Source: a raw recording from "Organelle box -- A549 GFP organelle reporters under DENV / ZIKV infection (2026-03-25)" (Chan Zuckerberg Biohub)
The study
Live A549 human lung adenocarcinoma cells, each well carrying one GFP-tagged organelle marker, were imaged in 3D every 6 hours on a spinning-disk confocal. Wells were infected with Dengue virus, infected with Zika virus, or left uninfected (two replicate wells). The collection lets organelle appearance and cell state be compared over time across these conditions.

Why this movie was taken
It is one field of an uninfected control well (A4), one of 17 uninfected fields with this marker; no virus was added. Left panel: GFP-tagged SLC3A2, a plasma membrane marker, as a maximum projection that may not span the cells' whole depth, shown with gamma 0.7; the brightest parts can saturate. Right panel: label-free phase of the same field, one plane, reconstructed from brightfield. There are only 4 frames, at 0, 6, 12 and 18 h after the first frame; filming began a few hours after virus was added to the infected wells. Scale 0.353 µm per pixel. Cells can move, divide or detach unseen between frames. Bleaching, drift and focus are not corrected. The field was not chosen for any event and may be uneventful.

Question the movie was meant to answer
Without virus, what happens over 18 h to the cells' number, shape and arrangement, and to the level and distribution of the SLC3A2 signal, if anything changes?

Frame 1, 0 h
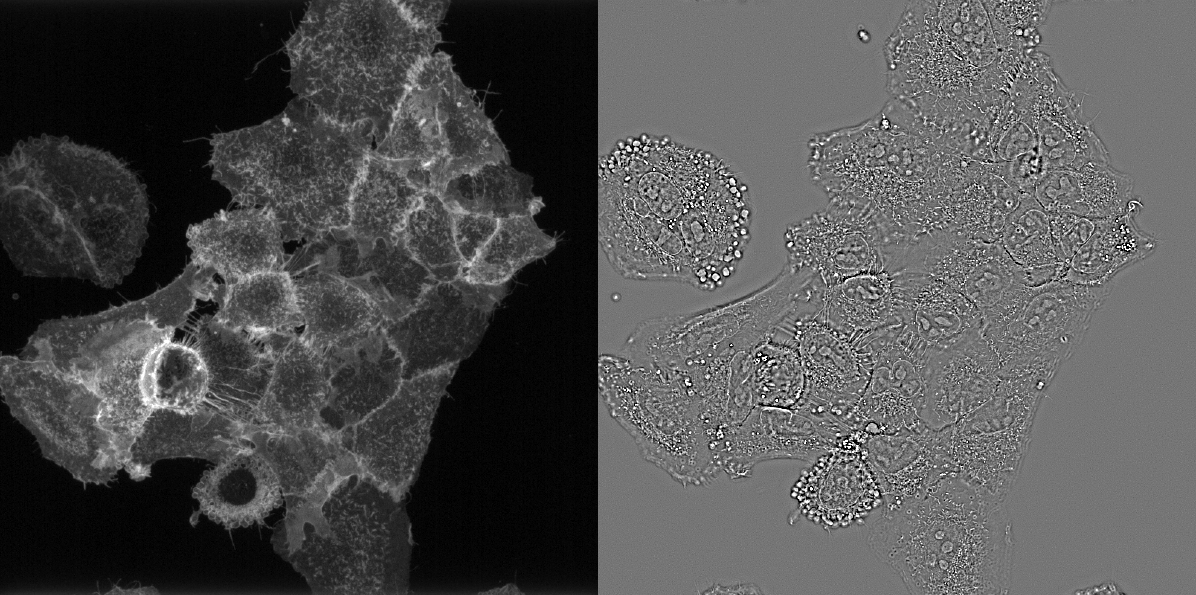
These A549 lung adenocarcinoma cells keep an epithelial habit, adhering to the substrate and one another as a cohesive island with room to spread. SLC3A2 (CD98 heavy chain) is known to pair with light chains such as LAT1 to bring amino-acid exchangers to the plasma membrane, and to bind β1 integrins, linking nutrient uptake to adhesion [PMC10562705]. GFP-SLC3A2 therefore outlines the cell surface. With no virus added, this well shows how growth, movement and membrane turnover alone alter that surface over 18 h.

The colony is already in close contact, though cells cover only about half of the field. SLC3A2 is strongest at junctions, where two membranes meet and stand upright, and in short rods and dots across the cells, probably microvilli and small folds. Fine processes span gaps between cells, and thin lamellae appear to overlap neighbours, suggesting active edges. Expression probably varies between cells, though thickness also affects brightness.

Two rounder cells, one intensely labelled, have dark centres, probably because the projection misses their tops. The lower one keeps a clear nuclear outline with nucleoli, so it has not entered open mitosis. The bright one shows no clear nucleus and has fibres stretched to its neighbours; it could be rounding for division or losing adhesion, since both leave retraction fibres [PMC10165398]. Apart from the island lies a dim group with at least three nuclei: an SLC3A2-marked border separates one from two others, which are probably two cells with a faint border or one binucleate cell. SLC3A2 rings the round bodies on this group's rim and around the lower round cell, so they are membrane-bounded blebs; some cells may be stressed even without virus.

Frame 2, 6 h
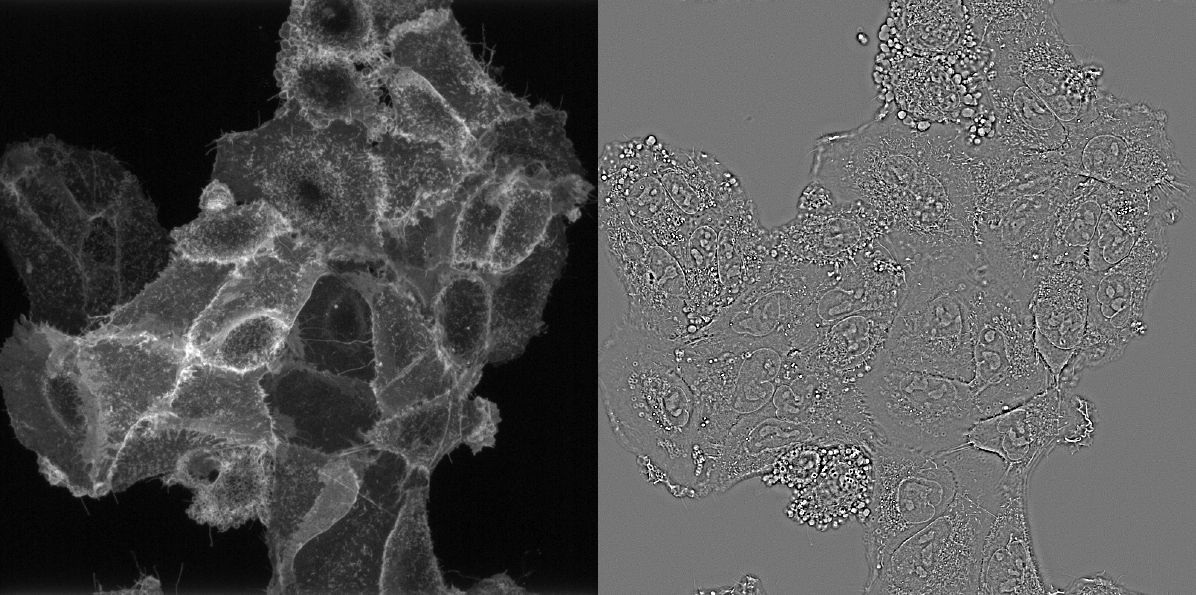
The uninfected colony stays alive and motile, and it probably gained cells. The detached group now has five nuclei in phase, up from about three. One still lies alone on its side of the long SLC3A2 border, while the two on the other side have become four, with new branching borders between them, so that side probably divided unseen; a cell arriving from beyond the field is less likely but possible. The group has also spread to meet the island. Survival there weakens my earlier reading of bleb-like bodies as stress; they may instead be reversible surface blebs. The lower rounded cell now looks like two adjoining bodies, each with a nucleus, also consistent with division, while two bleb-covered cells, perhaps new sisters, sit at the island's top. The brightest round cell cannot be identified with certainty. A strongly rimmed oval cell with an intact nucleus now lies nearly 30 µm away and could be that cell or a descendant.

Neighbours have exchanged places, closing the gaps around that cell while keeping SLC3A2-rich contacts. Two broad, dim cells now occupy the centre, one crossed by thin membrane strands, probably retraction fibres or bridges left by moving neighbours. Their dimness could reflect low expression, or flat membrane with few microvilli, rather than SLC3A2 loss.

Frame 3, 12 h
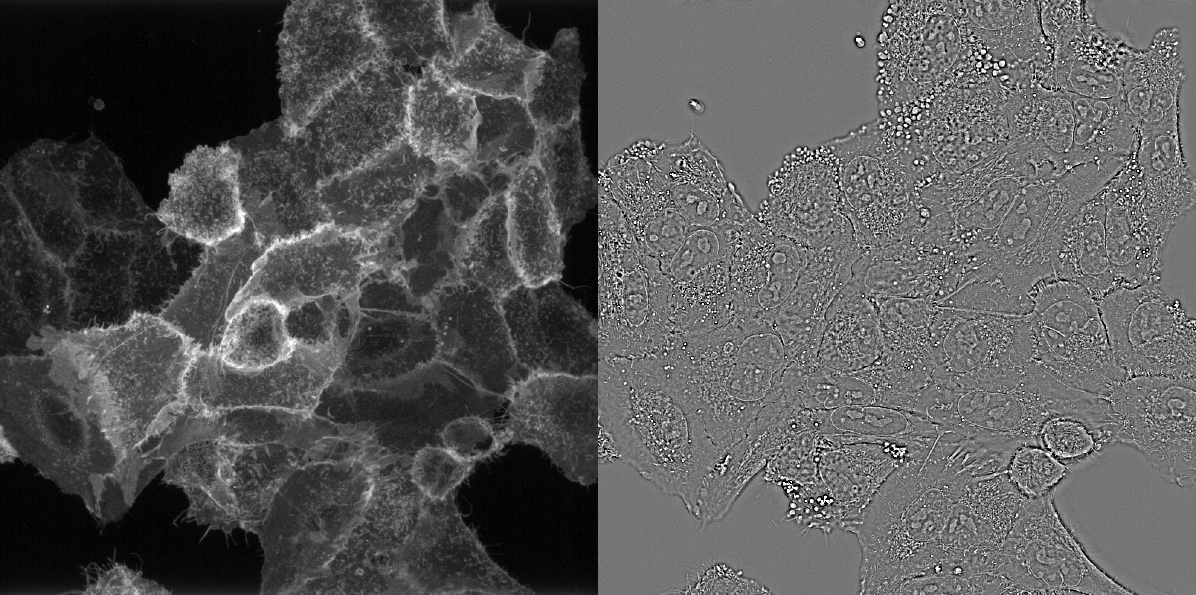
The colony keeps growing and closing up. At its lower right margin, two small, rounded cells, each under 25 µm across, now press together, ringed by SLC3A2 and sharply outlined in phase. They are probably daughters of a division completed unseen, not yet respread. Fine SLC3A2-marked fibres cross a small gap from beside this pair to the neighbouring cell, probably retraction fibres left by rounding, although new contacts could look similar.

The bleb-covered cells at the top have flattened into broad neighbours with a straight shared border and short surface rods, and the lower bleb-bearing pair has also spread, keeping blebs mainly at its outer edge. This strengthens the reading of reversible blebs, perhaps a store of membrane used in spreading after division.

Cells on the right now occupy former open space. The outermost reach the edge of the field, so some may have moved in from beyond it. At the upper left edge, a strongly labelled, ruffled cell with a single nucleus carries blebs on its free side. The once-detached group now abuts the island but stays dim, as do the flat central cells. SLC3A2 level therefore probably differs stably between cells, perhaps inherited by sisters, while junctional enrichment persists. Signal averaged over all covered area has hardly changed, so no colony-wide loss is evident.

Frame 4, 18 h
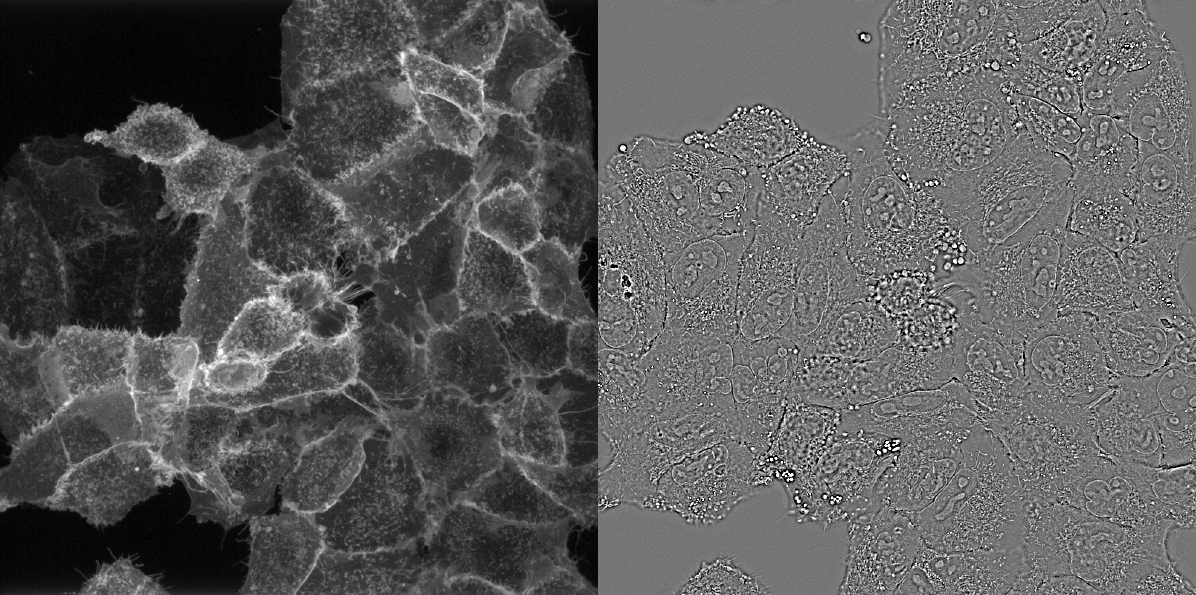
The uninfected colony keeps dividing and packing into a more continuous sheet, now covering about four fifths of the field. At its upper left edge, the strongly labelled, ruffled cell has given way to two smaller adjoining cells with nearly identical SLC3A2 levels, close to that of the cell they replaced, and dense surface projections. At the upper right, one strongly labelled cell has likewise given way to two narrow cells, similarly bright, along a straight shared border. Both pairs are probably daughters, which supports the idea that sisters inherit expression level.

In the centre, two rounded cells now press together, bleb-covered in phase, with dark middles where the projection probably misses their tops. SLC3A2-marked fibres stretch from them across a small new gap to a neighbour. These are probably retraction fibres, left as a mother cell rounded up and divided, though detachment or stress could look similar. Their blebs lie away from any outer edge of the colony.

The small pair at the lower right is no longer distinct, and spread cells fill the space beside it, consistent with daughters respreading.

Over 18 h, visible nuclei rise from roughly 30 to 50, while the covered area grows only about 1.5-fold, so cells are on average somewhat smaller in outline. SLC3A2 stays at borders and microvillus-like projections, varying between cells without obvious colony-wide loss or internalisation.

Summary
A549 cells grow as an adherent, motile epithelial island. SLC3A2, known to carry amino-acid exchangers and bind β1 integrins [PMC10562705], marks their junctions, probable microvilli, fine fibres, lamellae and blebs.

At 0 h, the island had open space around it, with an SLC3A2-dim group of about three nuclei lying apart. By 6 h that group had five nuclei and touched the island, probably through unseen divisions on one side of its main border, and neighbours had rearranged around two broad, dim central cells. By 12 h, bleb-covered cells at the top had flattened, cells occupied open space on the right, and a small rounded pair, probably new daughters, sat at the lower right margin. By 18 h, two strongly labelled cells, at the upper left edge and the upper right, had each apparently been replaced by two smaller ones, a bleb-covered pair trailed fibres in the centre, and the sheet was more continuous.

Division, spreading and migration thus probably filled the space together, while SLC3A2 stayed at the cell surface. No mitosis was clearly caught in progress, so each division is inferred.

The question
The movie answers most of it for this field. Visible nuclei, counted by eye, rise from roughly 30 to 50, and the cell-covered share of the field from about 53% to 81% (64% at 6 h, 74% at 12 h). Number thus grows faster than area, so cells become somewhat smaller on average and in closer contact. Division probably contributes (6, 12 and 18 h), but cells entering across the field's edges also do so or could, notably on the right at 12 h. Shape changes both ways: some cells round up while others flatten.

SLC3A2 remains at borders and surface projections in all four frames, with no obvious internalisation. Its mean signal over the covered area stays within about 4% throughout, so there is no colony-wide loss and no evident net bleaching. Bright and dim cells persist; the dim left-hand group falls by about a quarter as it spreads, perhaps from flattening. The average could still hide balanced changes such as bleaching against crowding, and the projection may miss cell tops. A second field of this well filled similarly while its mean rose by nearly a fifth, so a small rise may vary between fields.

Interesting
1. SLC3A2 level may be inherited. The left-hand group stays dim, at less than half the colony average, through apparent divisions, and both probable sister pairs at 18 h are similarly bright and match the cells they replaced. This could reflect stable differences in tag expression, or in microvillus density. Moderate confidence; test with frequent imaging, lineage tracking and a second membrane marker.

2. Blebs come and go without virus. They often line free outer edges (0 to 12 h), but also cover rounded cells inside the sheet (centre, 18 h), so rounding may matter as much as position. In other cells, rounding stores excess surface in bleb-like protrusions [PMC4807848]; here they could supply membrane for respreading, or reflect weak cortical attachment. Fairly sure of reversibility, unsure of function; image every minute with an actin marker and inhibit myosin II. Bleb-like bodies alone would be a poor sign of infection.

3. Small, SLC3A2-ringed cells sit within the outlines of larger neighbours in the centre-left (6 to 18 h). The main one has its own intact nucleus. They could be crowded cells lying over others, recent daughters, or, less likely, engulfed cells. Low confidence, as a projection merges depths; inspect the z-stacks and mix differently labelled cells.

